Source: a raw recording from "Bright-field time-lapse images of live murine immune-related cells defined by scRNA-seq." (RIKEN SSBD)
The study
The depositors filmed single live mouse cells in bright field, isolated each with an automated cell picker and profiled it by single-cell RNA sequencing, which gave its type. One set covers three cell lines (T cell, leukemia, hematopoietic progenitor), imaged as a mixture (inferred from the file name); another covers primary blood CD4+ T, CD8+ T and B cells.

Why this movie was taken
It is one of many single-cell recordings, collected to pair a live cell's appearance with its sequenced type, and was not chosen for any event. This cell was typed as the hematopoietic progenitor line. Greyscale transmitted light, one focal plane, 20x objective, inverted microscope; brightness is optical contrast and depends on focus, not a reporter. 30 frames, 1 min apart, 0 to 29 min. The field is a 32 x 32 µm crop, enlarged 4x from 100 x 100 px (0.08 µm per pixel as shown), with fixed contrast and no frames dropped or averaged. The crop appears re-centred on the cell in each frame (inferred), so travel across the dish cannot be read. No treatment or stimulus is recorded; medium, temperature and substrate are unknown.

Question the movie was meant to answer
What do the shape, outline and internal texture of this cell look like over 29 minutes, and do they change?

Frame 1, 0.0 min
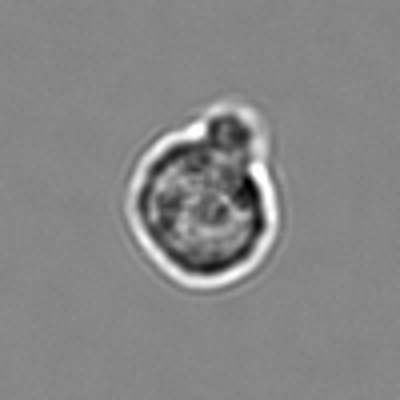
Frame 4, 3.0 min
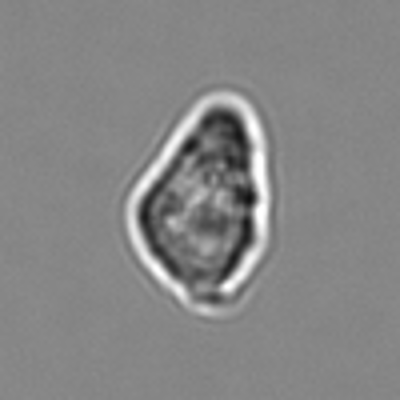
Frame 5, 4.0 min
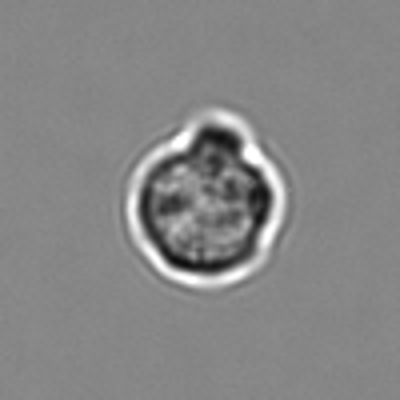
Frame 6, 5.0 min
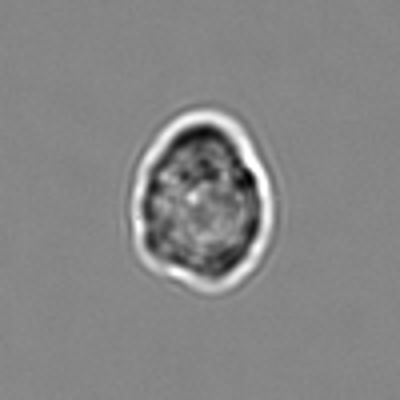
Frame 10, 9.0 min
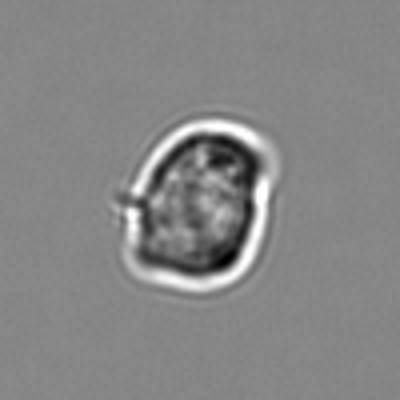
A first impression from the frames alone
One field direction keeps yielding for most of the movie, despite cell rotation. The notes say no lasting axis forms before 14 min, but the knob (0-4), dome (5-8), cap (9), point (10), knob and apex (11-13) and dome (14) all lie toward the same side of the field. After the lobe forms on the other side, that same sector still gives a point and flap (17-19), cones (20, 22), cap (21), edge break (23), corner (25) and low bump (27-28). The lobe and interior meanwhile appear to turn, so the site may be fixed to the surroundings rather than to the cortex. A local adhesion, a neighbouring cell, flow or a well edge could provide the cue; all of these are guesses. The crop hides the surroundings, and exceptions occur, such as the cap at 15 min.

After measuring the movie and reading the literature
One side keeps protruding; outside cue not shown
In one movie, a blood-progenitor cell pushed bumps out of the same upper side in 22 of 30 one-minute frames, mostly in the first 22 minutes, but the movie cannot tell whether something outside the cell or a short-lived bias within it sets that side.

The test that matters most could not be passed: whether the cell turned beneath a fixed protruding side. Interior matching is mostly no better than chance. One of 29 steps, 18-19 min, suggests a turn of about 50 degrees with the upper tip staying put; the best-matched step, 19-20 min, shows none. Same-well neighbours and contact imaging are unavailable. The cause is therefore untested.

What is seen, in one cell, is a persistent protruding side. A bump of at least 1 um points upper right in 22 of 30 frames: 14 of 15 at 0-14 min, 6 of 6 at 17-22 min, but only 2 of 7 afterwards. Only 11-14 frames reach 2 um. Four outline methods agree on the early bias (five-frame block p 0.004-0.010, somewhat optimistic); a fifth found none because its masks broke. After 15 min, with a large lower-left lobe masked, the bias is weak (p 0.04-0.14).

Faint fixed background texture let me place the crop in the dish, with all 131 frame pairs agreeing. The cell wandered for 14 min with under 1 um net movement, then travelled 40 um to the lower right after 19 min. That movement may be passive, as a smooth round cell in another movie also moved far. The bumps bear no relation to early travel, and the later lobe trails only loosely.

Position in the dish gives mixed evidence. The tip moves as much as the body, which disfavours one fixed contact. Yet it scatters half as much as expected when protrusions are reassigned in time, including when slow changes of direction are kept (p 0.033, the lowest that test can give). Brief successive adhesions would do this; so might recoil of the body when a bump extends. This counts against my preferred reading.

Of five other movies, one progenitor shows a similar upper-right preference, two cells show none, and two give biased outlines with optical or debris problems. One of those is a round cell biased the same way, so 1-2 um bumps there are doubtful. Enlargement and re-centring cannot make the larger ones.

An intrinsic short-lived bias is the plainest account (about 45%, inferred), an outside cue next (about 27%). Spontaneous polarity without a cue is published for zebrafish progenitors (PMC4328143) and reviewed for blebbing cells. The record does not mention this. Uncropped fields and faster imaging would decide.

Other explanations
1. Outside cue fixed in the field (short-lived adhesions, gradient, tilt): about 27%. For: tip steadier than both nulls; the one apparent turn with the tip staying; similar angle in other2. Against: one permanent contact or neighbour is disfavoured by tip movement and 40 um travel; bias fades after 22 min; no neighbour in the crop; two cells agreeing within 20 deg happens about 1 time in 9 (inference).

2. Migration axis: about 13%. For: later lobe lies 130-176 deg from travel in 4 of 5 steps at 19-24 min. Against: over 19-29 min only a loose trailing (mean cosine -0.38); early bumps unrelated to travel (mean cosine 0.09 next step, -0.11 previous); late travel is about 110 deg from the sector; travel may be passive, since round other4 covers 119 um of path.

3. Optical or processing artefact: about 15% for the 1-2 um bumps, small for the larger ones. For: round other4 gives the same upper-right bias. Against: bias persists with dark-rim outlines; main halo dipole only 0.08; background registers by translation alone, so crop rotation is unlikely.

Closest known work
Nearest opened: PMC4328143 (passages): zebrafish progenitors polarise spontaneously in uniform suspension. Same: cue-free persistent polarity. Differs: one stable bleb under LPA or confinement; here bumps come and go in a mouse line with no recorded stimulus. What is left as new is only this instance and its position in the dish.
PMC9337749 (passages): review; bleb sites can be set by external cues or intrinsic polarity. Other cell types.
PMC5010735 (passages): zebrafish progenitors alternate runs and tumbles; tumbles have undirected blebs, unlike the biased bumps here.
PMC2808253 (passages): T-cell uropod stability versus blebbing with frequent turning; drug and CXCL12 treated.
PMC2794375 (abstract seen; Methods passages opened): uropods in primitive haematopoietic cells; directional memory not seen in what I read.
PMC7010256 (not opened, abstract): leukaemia cells polarise spontaneously.

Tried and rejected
Loose outline followed diffraction fringes; replaced. Single largest peak over the whole movie gives mean vector 0.15, because the later lobe dominates; the lobe had to be masked, a choice made after seeing it. Threshold 45 gave p 0.82 for 0-14 min; masks broken at 3 and 11 min. Rotation by polar correlation and 2D matching: mostly not above null. Early bumps as a migration front: unrelated to travel. Single fixed contact: disfavoured. Slow direction change as the reason for the steady tip: not supported. Tracks of other2 and other3 have unlinked gaps and are unusable. Still cells show 18-22 um of track path and up to about 4 um in the first 3 min (other7), so stage jitter limits small steps; the tip test holds without those minutes (p 0.042). Processing: crops are single frames, one plane, 4x bicubic enlargement, no averaging or projection; this cannot create 2-5 um bumps. Re-centring hides travel but not direction. One plane and 1-min gaps can hide rotation and out-of-plane bumps.

